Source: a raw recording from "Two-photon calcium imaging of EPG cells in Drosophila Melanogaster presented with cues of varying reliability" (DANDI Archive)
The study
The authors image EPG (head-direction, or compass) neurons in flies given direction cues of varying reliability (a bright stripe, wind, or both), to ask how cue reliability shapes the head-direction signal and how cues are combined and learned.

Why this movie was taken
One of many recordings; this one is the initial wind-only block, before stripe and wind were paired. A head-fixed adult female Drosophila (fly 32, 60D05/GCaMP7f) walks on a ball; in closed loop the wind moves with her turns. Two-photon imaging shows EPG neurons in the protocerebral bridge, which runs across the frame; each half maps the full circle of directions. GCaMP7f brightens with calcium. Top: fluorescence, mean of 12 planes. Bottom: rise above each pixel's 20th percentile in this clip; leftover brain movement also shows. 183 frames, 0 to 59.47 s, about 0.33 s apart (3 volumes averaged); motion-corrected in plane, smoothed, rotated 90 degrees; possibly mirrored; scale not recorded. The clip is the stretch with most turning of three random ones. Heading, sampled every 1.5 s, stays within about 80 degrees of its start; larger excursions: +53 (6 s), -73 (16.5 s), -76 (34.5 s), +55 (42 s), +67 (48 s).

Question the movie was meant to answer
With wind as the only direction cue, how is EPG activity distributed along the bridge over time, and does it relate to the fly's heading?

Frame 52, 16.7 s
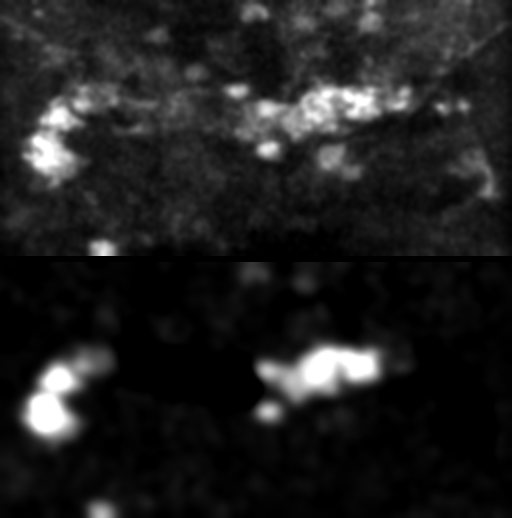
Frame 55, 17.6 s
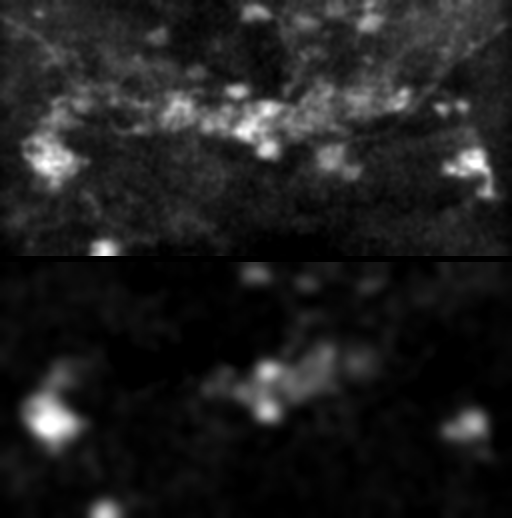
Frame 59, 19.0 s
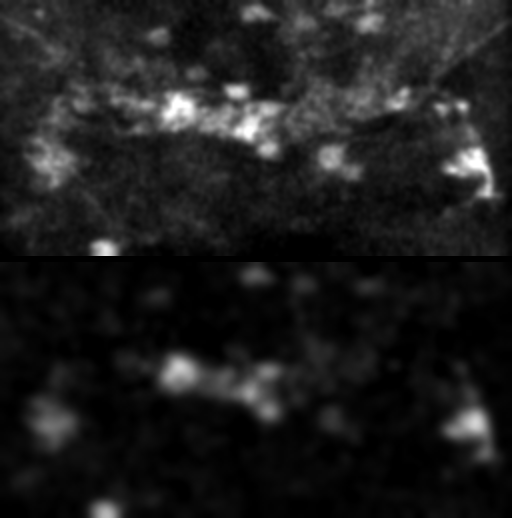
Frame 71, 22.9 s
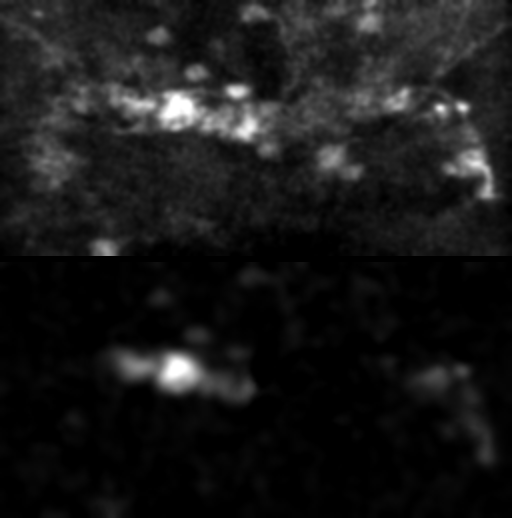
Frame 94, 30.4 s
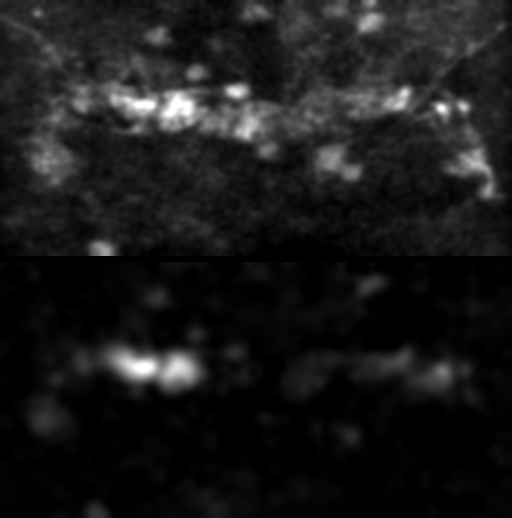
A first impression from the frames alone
A strong, compact bump leaves the forward position within a second, while a weak, broad bump stays near the same position for about six seconds. Frames: at 16.7-17.0 s these glomeruli are among the brightest of the clip, yet by 17.6 s the bump is already collapsing and moving back. From 34.6 s nearly the same glomeruli carry a dimmer, wider signal (also dimmer in raw fluorescence), and it stays there until about 41 s. Heading was similar on arrival (-73 and -76 degrees), and in both cases the listed heading returned to near zero within 1.5 s. Established: EPG bump strength can grow with turning. Inference: strength here may report movement drive rather than how firmly the bump is held. A fly turning little after 36 s would have a weak bump that neither P-EN input nor a changing wind signal moves. If so, the wind cue corrects the compass poorly unless the fly turns. Comparing the same glomeruli avoids most of the baseline-subtraction bias between positions.

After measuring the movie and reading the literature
Compass bump contrast mostly vanishes when measured
A fly's compass signal was about twice as strong on one visit to a direction as on a later visit, but the strong visit was longer in total, though broken up, and the weak one fits a direction map that shifts while wind is the only cue.

Compass neurons carry a bump of activity whose position should follow heading. The first reader compared two visits to one part of the bridge: a strong, compact one near 16.7 s that seemed to leave within a second, and a weak, broad one at about 35-41 s that seemed to stay.

The decisive tests, full-rate heading, walking speed and nozzle position, cannot be run here. This is one pair of events in one movie.

The strength difference is real: 2.4-fold by the paper's fit and 1.8- to 2.3-fold in 24 of 24 analysis variants. Raw signal and cell-body-like spots agree, and background is flat. Averaging three volumes blurs only about 0.33 s and cannot create it. The breadth difference depends on how the baseline is treated.

The dwell difference is mixed. The weak visit was one unbroken run of 6.2 s, whereas the run holding the strong peak lasted 3.6 s. But that run was the end of a visit recurring from 8.2 to 19.6 s, longer in total in 24 of 24 variants. On similar return turns the two bumps first shifted alike, 49 and 40 degrees, then diverged as the reader described. Across movies, stronger bumps left sooner in 0 of 6.

What stands out is arrival: a turn of about 85 degrees came with a bump shift of about 240 degrees. Afterwards the bump lay within 25-33 degrees of the first visit's offset, and 136-184 degrees from the offsets around it, in 24 of 24 variants. I infer a shifting compass offset. Tracking in this clip was loose but above all 34 time-shift controls. Only 2 of 4 wind-only clips could be measured, both loose (0.52, 0.55). The same fly with stripe and wind scored 0.91, but it turned far more, so that is not a clean control.

Movement drive is a known influence on amplitude (PMC9729112; PMC5440168). Sampled turns do not explain this pair, though finer turning or walking speed might. In the reader's favour, large bump steps came with turns: all five above 60 degrees had heading changes of at least 26 degrees, and none of 15 near-still intervals exceeded 47. Against the reading, a weak bump drifted 64 degrees at 51-55.5 s with almost no sampled turning, so correction need not wait for a turn.

The nearest known work is the source paper, where a single cue gives lower accuracy and a lower, wider bump than two. What remains new is one unexplained pair of events, and no rule.

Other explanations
1) First reader's reading: strength reports movement drive; a weak bump stays because nothing moves it (about 15%). For: longer unbroken weak run (6.2 against 3.6-4.6 s); divergence after the return turn; 0 of 15 intervals with heading change of 15 deg or less had a bump step above 47 deg; published amplitude-turning coupling. Against: similar sampled turns (60 then 79 deg; 85 then 85) with 1.8-2.4-fold different amplitude; weak amplitude-turning relation here (rho 0.15, p 0.36; 0.23, p 0.16); a weak bump did move, from -131 to -67 deg at 51-55.5 s, while sampled heading stayed within 2-13 deg.
2) Real heading differed from the 1.5 s samples, or wind itself held the bump (about 10%). Not excludable; sampled 9, 16, 1, 13 deg argue against.
3) Artefact of focus, baseline, saturation, plane averaging or excerpting (about 5%). Strength difference: raw signal, background, spots and 24 of 24 variants argue against. Breadth: yes, baseline choice decides it.
4) Two coexisting bumps at 40.8-41.5 s: template weights 0.56-0.60 and 0.36-0.49, but the profile nearly matches 19.0 s, when one broad bump sat near -40 deg; a passing broad bump is simpler, though not proved.

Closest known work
Nearest: PMC12321575 (opened, large part): same dataset; one cue gives a lower, wider bump and lower encoding accuracy than two. Differs: block averages, no moment-to-moment dwell against amplitude.
PMC9729112 (opened, passages): Fig. 4d,e, EPG bump amplitude correlates with rotational speed, partly through ExR2 dopamine. Same as the 'movement drive' idea; differs: visual cue, no dwell analysis.
PMC5440168 (opened, passages): in the bridge, E-PG bump intensity, not width, increases with angular velocity; tracking in darkness shows some drift. Differs: no wind, no dwell.
PMC10060160 (abstract only): drift and reorientation in a head-direction population. Differs in system and method.
Kutschireiter et al., Bayesian inference in ring attractor networks: seen only as a reference, not opened.
Left as new: only one unexplained event pair, no general result.

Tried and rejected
Broader second bump by the paper's dF/F fit: not found; z-scored bins and coherence do give it. Stronger bumps leave sooner: 0 of 6 movies. My own opposite impression, that stronger bumps stay longer, is also not general: after smoothing it exceeds the null in 3 of 6 and vanishes in main. Sampled turning predicting amplitude in main: weak. Offset tracking in flies 39 and 38: fails (33 and 34 of 34 time shifts do at least as well); an earlier best-of-two-signs value is not used. Correction only at turns: contradicted at 51-55.5 s. Two coexisting bumps: replaced by a passing broad bump. Focus or baseline artefact for strength: rejected. A check failed on a missing module. Searches found no paper on EPG dwell against amplitude under wind; weak evidence of absence.

